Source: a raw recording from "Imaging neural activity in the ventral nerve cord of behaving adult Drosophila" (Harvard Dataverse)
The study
The authors open the dorsal thorax of adult flies so that nerve cord neurons can be imaged by two-photon microscopy while the tethered fly moves its legs on an air-supported ball.

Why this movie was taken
It is one whole trial of many, collected to learn when these neurons, which project from the nerve cord to the brain, are active during spontaneous behaviour. Adult female, MAN split-Gal4 > GCaMP6s, tdTomato. Left: x-z cross-section of the neck connective, cutting axons of a dorsal and a ventral pair; individual spots are not identified and others may be present. Cyan: GCaMP6s (calcium); red: tdTomato (activity-independent); white: both. Cyan rising relative to red reports calcium; shifts or changes shared by both suggest tissue motion. 0.104 µm/px horizontally; vertical is depth, scale unknown, spots elongated by optics. Each frame averages 2 scans, smoothed, fixed contrast, no motion correction added. Right: simultaneous infrared side view; yellow is a computed tint marking movement. One snapshot per frame, so steps and walking direction are not resolved. 300 frames, 0.821 s apart, 0-245.4 s. No air puff detected. Left/right unrecorded; no control group.

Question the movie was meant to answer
Does calcium in these axons change over the trial, and how, if at all, do changes relate to the fly's movements?

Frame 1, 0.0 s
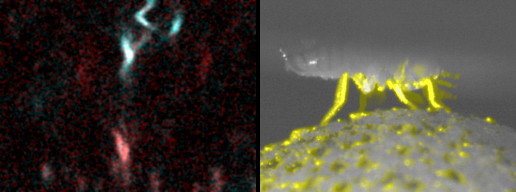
Moonwalker ascending neurons have their cell bodies in the ventral nerve cord and send axons through the neck to the brain, so they can report the state of the body or legs to brain circuits. Earlier activation experiments linked the wider moonwalker line to backward walking, with descending neurons as the main drivers and the ascending neurons contributing. When spikes open voltage-gated calcium channels, calcium binds GCaMP6s and brightens it, and the signal decays over a second or more, so it follows bouts better than single steps. tdTomato marks the same axons regardless of activity. The trial asks whether these axons' calcium changes as the fly behaves spontaneously.

At the start the fly is active: the movement tint covers several legs and much of the ball surface, consistent with the legs turning the ball, though one snapshot cannot show gait or direction. In the connective, the upper group of processes, probably dorsal, is rich in GCaMP6s relative to tdTomato, while the main deeper profile, possibly ventral, is dominated by tdTomato. The upper axons may already hold raised calcium during this movement, but unequal expression or light loss with depth could give the same contrast. Only a change in this ratio over time, compared with quieter periods, can separate these.

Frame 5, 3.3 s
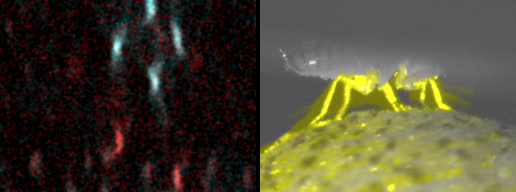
The fly keeps moving, and its nerve cord is carried along with it. The legs change posture between snapshots and movement is marked on several legs throughout, with less on the ball surface at 1.6 s, so the behaviour is probably one continuing active bout. In the connective, the axon profiles jump and bend within a single 0.8 s step, far too fast for growth or remodelling. Leg and body muscle forces probably tug on the neck tissue, though gut or haemolymph movements could add to this.

The upper axons stay rich in GCaMP6s and the deeper ones stay dominated by tdTomato, with no clear, lasting change in either balance. Steady calcium during the bout fits this, but so does unequal expression or depth loss. The upper profile is compact and bright at 1.6 s, then appears as two dimmer profiles at 2.5 s. Averaging two displaced scans can double one axon this way, so the number of upper processes noted earlier cannot be trusted, and this dimming is not evidence of falling calcium.

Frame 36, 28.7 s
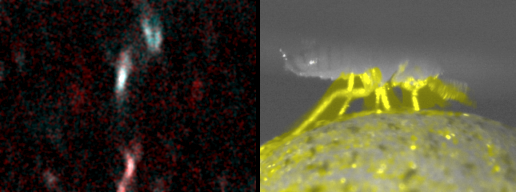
Calcium in the upper axons stays high through a brief halt, then falls and rises again while the fly drives the ball. At 5.8 s the ball and most legs are still and only a foreleg moves, yet both profiles remain GCaMP6s-rich, easing only slightly before movement resumes at 7.4 s. They stay high to about 18 s, soften at 20.5 s, become tdTomato-weighted by 23.8 s, are lowest at 25.5 s and regain GCaMP6s at 26.3-27.9 s. Doubling by tissue motion can dim these profiles, but it should not tilt the balance between two proteins in the same axons. Fixed differences in expression or depth cannot explain the swing either, so the earlier high ratio probably included raised calcium, with spiking easing off and GCaMP6s unloading over seconds.

The deeper axons become slightly paler but stay tdTomato-dominated, so any rise there is small and uncertain.

These axons therefore do not simply report moving versus still: calcium is high in a near-halt and low during wide ball movement at 24.6 s. The recovery begins at 26.3 s, just as leg movement slackens for one sample. They may track a particular action or leg state, perhaps a change from steady stepping, but one coincidence cannot show this.

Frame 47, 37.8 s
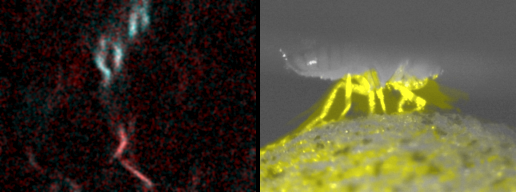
The upper axons lose calcium and regain it a second time. Both upper profiles slide together from GCaMP6s-rich at 28.7 s to more tdTomato-weighted by 30.4 s, reach a low around 32.8 s, then turn GCaMP6s-rich again by 34.5 s and stay so to 37.8 s. A fall over about 4 s and a recovery within 1.7 s suit GCaMP6s, which brightens quickly when spiking resumes but releases calcium slowly. The shared timing suggests common drive to these axons, though motion swapping similar axons into the plane is not excluded.

The deeper axons stay tdTomato-dominated throughout despite large bends, so the swing is not a field-wide change in detection.

The legs keep moving during both the low and the recovery, so movement alone again fails to predict calcium. Movement on the ball is more extensive at 34.5 and 36.1 s, so the rise may accompany stronger leg drive, but ball movement was also widespread at the earlier 24.6 s low.

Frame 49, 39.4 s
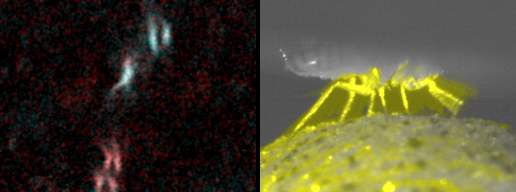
The upper axons hold their raised calcium while the fly keeps moving. Both upper processes stay GCaMP6s-rich at all three time points, extending the high state that began at 34.5 s to about 5 s. The previous fall was already visible within 1.7 s of its start, so indicator left over from one brief burst would probably have begun to fade by now. Continued or repeated spiking is more likely, though spikes themselves are not resolved.

The lower of these two upper processes merges from a doubled loop into one bright profile at 38.6 s, then dims slightly by 39.4 s. tdTomato follows the same course, so this is the connective shifting, not a calcium pulse. The deeper axons double and move but stay tdTomato-dominated.

The legs change posture at each snapshot, and the ball is widely marked at 38.6 s, so the high state accompanies vigorous leg activity. Similar ball movement during the 24.6 s low still argues against a simple link.

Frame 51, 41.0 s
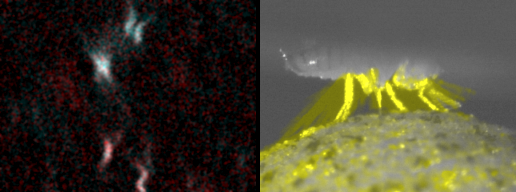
Calcium in the upper axons may be starting to ease after its plateau of about 5 s, but the change is still small. Both upper processes shift from clearly GCaMP6s-rich at 39.4 s to a more even balance with tdTomato at 40.2 s. At 41.0 s they keep a modest GCaMP6s bias, far from the tdTomato-dominated lows. A slight drop in spiking, with the indicator slowly releasing calcium, would produce this, but so could noise in profiles dimmed by doubling.

The lower of these processes splits into a V and then fuses into one bright patch. tdTomato brightens with it, so the patch reflects realignment of the moving connective rather than a calcium pulse. The deeper axons look slightly paler at 41.0 s but stay tdTomato-weighted, so any rise there is unproven.

The legs change posture throughout, while movement on the ball lessens at 41.0 s. The softer calcium signal was already present at 40.2 s, when the ball was widely marked, so weaker leg drive does not clearly explain it.

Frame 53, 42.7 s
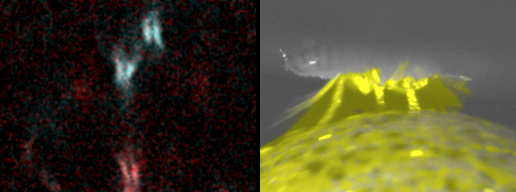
The upper axons still hold raised calcium, so the softening at 40.2-41.0 s was not the start of a sustained fall, as I suggested; it was a small dip or noise. Both processes are clearly GCaMP6s-rich again at 41.9 s and remain so at 42.7 s, extending the high state to about 8 s. GCaMP6s would probably have faded visibly by now without renewed calcium entry, so ongoing or repeated spiking is likely.

At 41.9 s each upper process splits into two copies with similar sideways spacing, which suggests the connective moved almost as a unit between the averaged scans rather than extra axons appearing. The deeper axons shift and blur too, yet stay tdTomato-dominated, showing no clear calcium rise.

The legs keep moving, and at 42.7 s one is blurred by a fast swing while the ball is marked almost everywhere. Calcium was already high at 41.9 s, with far less ball movement, so the signal does not simply scale with leg drive.

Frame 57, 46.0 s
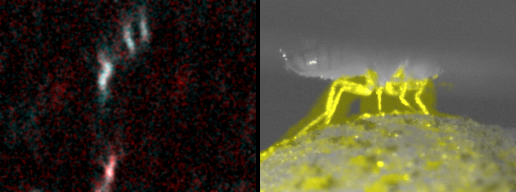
Calcium in the upper axons probably dips partway and begins to recover, ending the steady high state of about 8 s. The lower of the two processes shifts first, mixing GCaMP6s with tdTomato at 43.5 s while the uppermost stays GCaMP6s-rich. By 45.1 s both are near balance or slightly tdTomato-weighted, and at 46.0 s both regain a modest GCaMP6s bias. A brief easing of spiking, with the indicator unloading over about 2 s and then brightening quickly, would fit, but the dip is shallower than the earlier lows and partly within noise.

At 46.0 s only the uppermost process is doubled, so the connective probably bends locally rather than always moving as a unit; a neighbouring axon is also possible. The deeper axons' brighter, paler cores at 43.5 and 46.0 s coincide with compact profiles and are not a clear calcium rise.

The legs keep moving as ball movement lessens from 44.3 s. Weaker leg drive could accompany the dip, but calcium recovers at 46.0 s without renewed ball movement.

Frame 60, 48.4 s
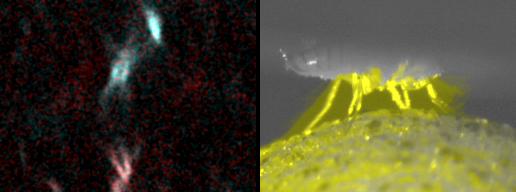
Calcium in the upper axons climbs back to a clearly high level, so the shallow dip around 45 s looks like a brief easing of activity rather than the start of a long low. The balance moves steadily toward GCaMP6s in both processes, from a modest bias at 46.0 s to a strong one by 47.6-48.4 s. Renewed spiking, with calcium entry outpacing the indicator's slow unloading, would explain this. The uppermost process's extra brightness at 48.4 s partly reflects two copies merging into one compact profile, but merging alone would not change the protein balance.

The deeper axons double widely at 46.8 s, with a larger spacing than the upper ones, so the connective probably shears or bends with depth. They stay tdTomato-weighted; their slight paling at 48.4 s is not a convincing rise.

The fly drives the ball hard again at 46.8 s, when its surface is streaked and widely marked, and the legs keep changing posture. Stronger leg drive may therefore accompany this rise, although recovery was already beginning at 46.0 s and calcium stays high at 47.6 s despite less ball movement.

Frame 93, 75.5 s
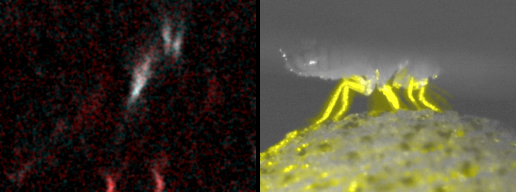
Calcium in the upper axons makes its largest swing so far, falling slowly and returning fast. From about 50 s both processes lose GCaMP6s relative to tdTomato at every sample, reach a deep low at 57.5 s, and are GCaMP6s-rich again by 59.1 s, within two steps. The smooth eight-second fall suggests that spiking became sparse while GCaMP6s unloaded; the abrupt rise suggests a new volley. The high state then lasts to about 70 s apart from a short dip at 66.5 s, falls to near balance by 73.9 s and stays there to 75.5 s, suggesting weaker or sparser firing.

The deeper axons stay tdTomato-weighted but become clearly paler at 67.3-69.0 s, so they may carry a modest calcium rise of their own; they do not join the large fall and return of the upper axons, so a detection-wide change is unlikely. At 66.5 s the two upper processes become four through equal displacement; at 75.5 s the deeper ones separate much more widely, again suggesting shear.

The blurred, widely marked ball at 52.5 s shows vigorous leg drive during falling calcium, weakening my idea that stronger drive raises it. Forelegs are lifted ahead of the head at 57.5 and 58.3 s, spanning the low and the start of the rise, so that action may belong to either.

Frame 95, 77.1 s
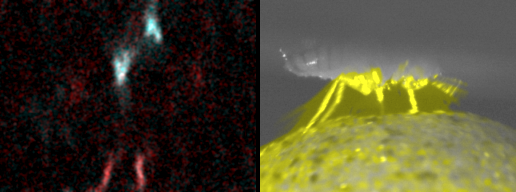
Calcium in the upper axons rises sharply. Both go from near balance with tdTomato at 75.5 s to clearly GCaMP6s-rich by 76.3 s and stay high at 77.1 s, so a new or stronger volley of spikes probably arrived within a single 0.8 s step. At 76.3 s the two axons appear as four similarly displaced profiles, all GCaMP6s-rich, so motion cannot account for the shift. The brighter patches at 77.1 s partly reflect copies overlapping again. The deeper axons jump and bend, yet stay tdTomato-dominated, so the upper axons probably respond selectively.

The fly's movement also returns in this step, but as a resumption rather than a fresh start: legs and ball slacken for about one sample at 75.5 s, then movement again fills most of the space beneath the body and covers the ball at 76.3 and 77.1 s. The rise at 26.3 s likewise began as leg movement slackened. A brief check in stepping, a change of stance or the restart itself could recruit these axons through leg sensory or motor-circuit input, but snapshots cannot show which came first. The vigorous driving during low calcium at 52.5 s suggests the type of movement matters, not just its amount.

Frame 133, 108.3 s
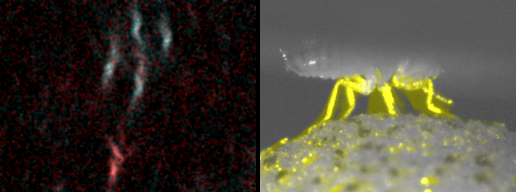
Calcium in the upper axons is high from 77.1 to 92.7 s, sinks in stages to a low at 98.5 s, returns within one 0.8 s step at 99.3 s and stays high until a brief easing at 108.3 s. Both processes are tdTomato-weighted at 97.7 s although their profiles are single and compact, so doubling cannot explain that low. Firing probably became sparse for several seconds, letting GCaMP6s unload, with a small reload around 96-97 s, then resumed abruptly. At 108.3 s all four displaced profiles keep only a modest GCaMP6s bias, suggesting a short lull in spiking.

The deeper axons jump, double and bend, yet stay tdTomato-dominated, so this again looks selective for the upper axons.

The fly drives the ball similarly widely at 87.8 and 92.7 s, when calcium is high, and at 97.7 s, when it is low. Calcium then recovers while leg movement slackens, from 98.5 to 100.2 s, which argues against a surge of leg activity as the trigger and resembles the slackening before the 76.3 s rise. Slackening is not enough alone: at 95.2 s the ball also slows, yet calcium only pauses in its fall. A particular action or stance remains possible, but these snapshots do not identify one.

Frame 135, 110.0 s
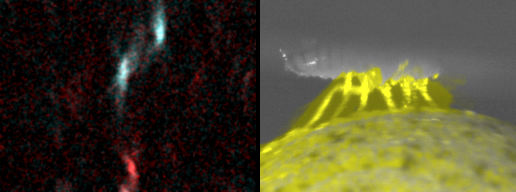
Calcium in the upper axons rebounds within one 0.8 s step, so the easing at 108.3 s was probably a brief lull in firing. Both processes go from a modest GCaMP6s bias to a strong one at 109.2 s and hold it at 110.0 s, as expected if a fresh volley of spikes reloads the indicator. Part of the brightening comes from displaced copies collapsing into two compact profiles, but that alone would not shift the balance away from tdTomato. The deeper axons also become more compact at 109.2 s yet stay tdTomato-dominated, so the rise again looks selective.

The fly resumes its leg drive over the same interval after a short check: ball movement is sparse at 108.3 s, broader at 109.2 s and nearly complete at 110.0 s, when several legs are blurred. As at 75.5-76.3 s and 98.5-100.2 s, calcium rises around a slackening of movement, in the gap or at the restart, rather than with the strongest driving. Calcium is already high before ball movement peaks, but the snapshots cannot establish which began first, and the 97.7 s low shows that driving alone is insufficient.

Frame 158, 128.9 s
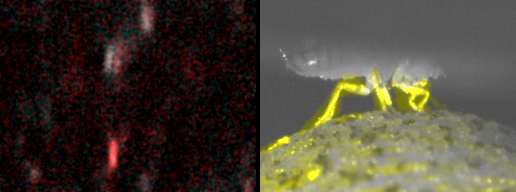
Calcium in the upper axons stays high for at least 10 s, then drains to its deepest low so far before starting back. Both processes are GCaMP6s-rich in most samples to 121.5 s, approach balance with tdTomato at 122.3 s, and fall at every step until 128.1 s, when little GCaMP6s signal remains. At 128.9 s both jump partway back. The plateau probably needed repeated firing; the smooth six-second fall suggests that firing then nearly stopped while GCaMP6s unloaded, with a time constant of about 4 s. At 122.3 s the profiles are single and compact, so doubling cannot explain the shift; the deeper axons stay tdTomato-dominated, with no matching fall.

The fly keeps driving the ball through almost all of this decline. Its similar postures at 122.3 and 125.6 s, with a foreleg reaching forward, are probably matching step phases rather than a pause, because the legs are rearranged between them and the ball is widely marked. By 128.9 s a foreleg is folded beneath the front of the body and movement around the legs drops sharply, just as calcium turns upward. The axon profiles shift dorsally together, suggesting the new posture displaces the connective. A change of stance or a check in steady stepping may therefore coincide with renewed firing.

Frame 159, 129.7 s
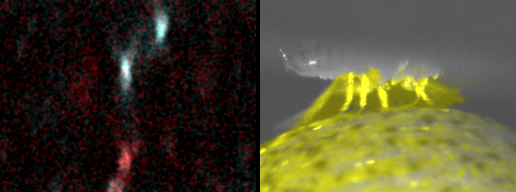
Calcium in the upper axons surges within a single 0.8 s step, completing the rise that began at 128.9 s. Both processes go from near balance with tdTomato to strongly GCaMP6s-rich, which probably means a new volley of spikes brought calcium in much faster than the indicator can release it. Their profiles also become more compact, adding brightness, but that alone would not change the protein balance. The deeper axon bends and dims yet stays tdTomato-dominated, so the rise again looks selective.

The fly leaves its quieter posture at the same time: the legs are rearranged, and movement again fills the space beneath the body and much of the ball. The upper and deeper profiles shift ventrally and sideways together, partly reversing the earlier dorsal shift, which supports posture moving the connective.

Like the rises at 76.3, 99.3 and 109.2 s, this one falls around a short slackening of movement. Here calcium already began to climb in the quieter sample, before vigorous driving returned, so the check or change of stance is a better candidate than the driving itself. The snapshots are still too sparse to settle the order, and the connection remains an association.

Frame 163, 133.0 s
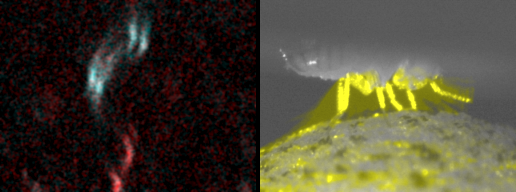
Calcium in the upper axons probably dips partway after the surge, then recovers, without reaching the tdTomato-weighted lows seen earlier. Both processes keep a GCaMP6s bias at 130.5 s. The lower one then nears balance with tdTomato at 131.3 and 132.1 s, while the uppermost stays modestly GCaMP6s-rich. By 133.0 s both are clearly GCaMP6s-rich again, even though doubling makes them dimmer. A short easing of spiking followed by renewed calcium entry would fit, though the dip is small. As around 43.5 s, the lower process comes closer to balance, but it usually carries slightly less GCaMP6s than the uppermost, so this is only a weak hint of different drive.

The deeper axons bend and separate but stay tdTomato-dominated.

The fly keeps moving its legs while ball movement shrinks to a minimum at 132.1 s and partly returns at 133.0 s. The dip begins before that minimum and calcium is strong again at 133.0 s despite only patchy ball movement, so the recovery once more follows a slackening rather than strong driving.

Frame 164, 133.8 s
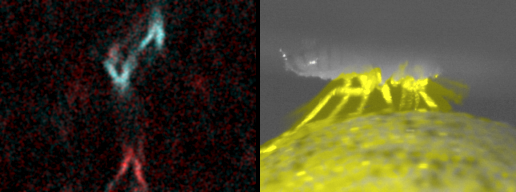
The upper axons hold high calcium as the fly goes back to driving the ball hard. Both processes stay clearly GCaMP6s-rich, perhaps slightly more than at 133.0 s, so firing probably continues after the partial dip. The deeper axon remains tdTomato-dominated. Movement spreads from patches to nearly the whole visible ball and the legs are rearranged, yet calcium had already recovered before this sample. That fits leg drive accompanying the high state, but not a simple scaling with it, and the order of onset remains unresolved.

The connective is still being jolted. The copies of the uppermost axon meet dorsally and splay ventrally, those of the lower process do the reverse, and the deeper axon splays ventrally again. Because depths are probably scanned in sequence, side-to-side rocking during each scan could draw these alternating bends, so my earlier inference that the connective shears with depth is weaker than I stated.

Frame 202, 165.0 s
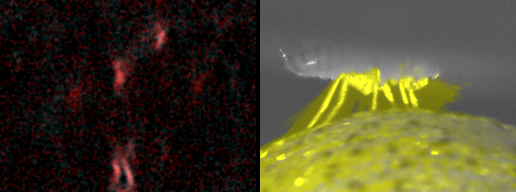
The upper axons sustain high calcium with short partial dips and then lose it in one of the deepest lows so far. Both processes are mostly GCaMP6s-rich to 156 s, with the lower one more evenly balanced at 138.7 s and both near balance at 146.1 s before a one-step recovery. From 157 s they fall steadily, are tdTomato-weighted at 160.0 s and strongly so by 165.0 s, with only a small rebound at 162.6 s. Repeated firing probably maintained the high state, then became sparse for several seconds while GCaMP6s unloaded. At 165.0 s the upper profiles are compact yet more tdTomato-weighted than the deeper axons, so fixed expression or depth loss cannot explain the usual contrast.

The fly keeps driving the ball on both sides of this change. The ball is streaked at 143.7 s with high calcium and again at 160.0 s with falling calcium, and almost all of it is moving at 165.0 s in the low. Like 52.5 s, this pairs low calcium with sustained driving. Fast driving does not reliably silence these axons either, since calcium was high at 133.8 s; the apparent speed of the ball does not separate the two states.

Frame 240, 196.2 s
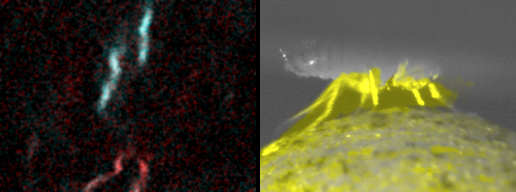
The upper axons stay at low calcium far longer than before, then return to strong activity. Both processes remain tdTomato-weighted from about 158 to 176 s, with small partial rises around 168 and 171.6 s that fade again, so firing was probably sparse rather than absent. Calcium climbs from 176.5 s and both are GCaMP6s-rich by 178.2 s, so renewed spiking has reloaded the indicator. It eases modestly at 182-186 s, with the lower process closer to balance, then is at its highest of this interval around 191-192 s and still high at 196.2 s. The deeper axons remain tdTomato-dominated.

The fly keeps moving its legs and the ball through the long low with no clear halt, so these axons can stay quiet during sustained leg activity. The recovery at 176.5 s comes without an obvious slackening of movement, unlike several earlier rises, so a slackening is not required. When the ball does slow at 183.1 s, calcium is already high and changes little. The amount of movement does not explain these states.

By 196.2 s the upper profiles form long, bent bands and the deeper ones splay, probably because the connective moved during and between scans.

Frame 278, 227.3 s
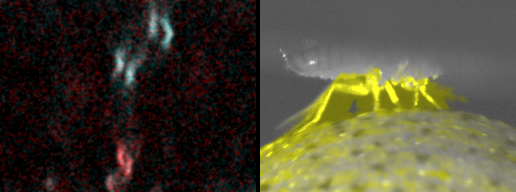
The upper axons pass through three separate calcium falls, not one long decline. Both drop from GCaMP6s-rich at 198.7 s to tdTomato-weighted at 200.3 s, climb back to a GCaMP6s bias by 207.7 s, and then drain to a deep low at 215.1 s. A partial rise at 217-218 s fades, a larger one reaches a slight GCaMP6s bias at 222.5 s and fades by 225.8 s, and a third step makes both clearly GCaMP6s-rich at 227.3 s. Separate volleys of spikes, each followed by slow unloading of GCaMP6s, would give this sawtooth. The deeper axons stay tdTomato-dominated; their pale core near 200 s coincides with a compact, bright profile.

The fly reaches a foreleg ahead of its head at 201.1, 211.0 and 216.7 s, while calcium is reduced, but it also reached at 39.4 and 146.9 s with high calcium, so reaching does not mark the low state. Ball movement slackens as the rises at 216.7 and 226.6 s begin, resembling 128.9 s, yet the rise at 220.8 s occurs with the ball widely moving. Widespread ball movement also accompanies low calcium at 211.7 s and raised calcium at 222.4 s, so its extent alone does not predict these axons' state.

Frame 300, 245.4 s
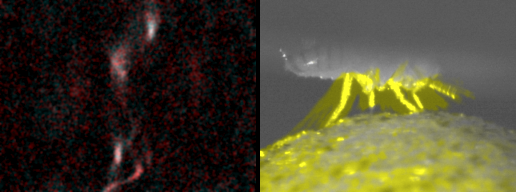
The upper axons finish the trial with one more long active phase and a fall. Both stay GCaMP6s-rich from 227.3 to 242.1 s and are strongest around 231-242 s, so repeated firing probably sustains calcium. By 245.4 s the lower process is tdTomato-weighted and the uppermost near balance, as expected if spiking eases and GCaMP6s unloads within about 3 s.

The deeper axons turn paler from about 237 s and remain so at 245.4 s, when the upper ones fall. Their GCaMP6s signal brightens while tdTomato barely changes, and even dim, doubled profiles are paler at 239.7 s, so neither tdTomato loss nor bright-core clipping explains it. A modest calcium rise is plausible, as during the similar paling at 67-69 s, though a different axon may have moved into the plane.

The fly extends a foreleg forward at 239.7 s, during high calcium, again showing that reaching does not mark low activity. Ball movement is sparse then but widespread at the 245.4 s low. The trial therefore shows clear calcium swings in the upper axons. Neither the extent of ball movement nor these postures predicts their level, although several rises coincided with short slackenings of movement; a more specific action or leg state remains possible.

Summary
Moonwalker ascending neurons carry signals from the nerve cord to the brain. Spiking admits calcium, which brightens GCaMP6s quickly and fades over seconds; tdTomato marks the same axons regardless of activity. The upper processes, probably the dorsal pair, alternated between high and low calcium in a sawtooth. The main highs were about 0-18, 34.5-42.7, 59-65, 76.3-92.7, 99.3-121.5, 129.7-156 (with partial dips), 178-198.7 and 227.3-242.1 s. Clear lows were deepest at 25.5, 32.8, 57.5, 98.5, 128.1, 165, 200.3, 215.1 and 225.8 s, with another fall by 245.4 s; the longest lasted from 158 to 176 s. The largest rises took one or two 0.8 s steps, suggesting volleys of spikes, while long falls drained over about 4-9 s, slow enough to include indicator unloading and some residual firing. The deeper axons, possibly ventral, stayed mostly tdTomato-dominated, paling at 67-69 s and after 237 s. The fly moved its legs in nearly every sample, with one near-halt at 5.8 s, and the connective was jolted throughout, doubling and bending the axon profiles.

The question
The movie answers this partly. Calcium clearly changes in the upper axons: they are GCaMP6s-rich at 77.1 and 133.0 s but tdTomato-weighted at 57.5, 128.1, 165.0 and 215.1 s, while the deeper axons do not follow. Tissue motion alone should not shift the balance of two proteins in the same axons. The extent of movement does not set calcium: it was high at the 5.8 s near-halt and during hard driving at 133.8 s, and low during driving at 52.5 and 165.0 s. There is a looser link with transitions. Several rises (26.3, 75.5-76.3, 98.5-99.3, 108.3-109.2, 128.9-129.7 and 226.6-227.3 s) coincided with a short slackening of leg or ball movement, more often than chance timing within this trial would give, and no deep low contained a marked slackening of the ball. Other rises (33.7, 176.5 and 220.8 s) had no clear slackening, and three trials from two other flies did not consistently repeat the link. Other work found these neurons active mainly in pushing and backward walking and more weakly in forward walking (PMC10076225), which would fit such changes of action, but direction and pushing cannot be read here. Forward foreleg reaches occurred in both states. One fly cannot establish a cause.

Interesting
1. The upper axons can stay high or low for 15 s or more although the legs keep moving, and often switch to high around a brief check in stepping. They may encode a lasting behavioural or internal state, or a repeated action such as pushing. The swings are well supported, but their meaning is not. Align full-rate calcium ratios with 3D leg tracking and ball rotation, and model the indicator's decay.

2. The two upper processes change almost together, but the lower one usually holds slightly less GCaMP6s relative to tdTomato and tends to change a little earlier, as at 43.5 and 51.7 s. They probably share common drive, with perhaps some independent input. Confidence is low, because depths are probably scanned in sequence and the small lead could come from that. Register the axons, trace them to known sides, and test for differences linked to left or right leg actions.

3. The deeper axons pale after 237 s and stay pale as the upper axons fall. Their GCaMP6s rises while tdTomato barely changes, so tdTomato bleaching does not explain it, and a similar paling occurred at 67-69 s. A separate calcium rise is plausible, and deeper axons of another fly in this dataset also brightened at times, but another axon entering the plane remains possible. Compare raw channel intensities across trials, using volume imaging and a calcium-insensitive GFP control.

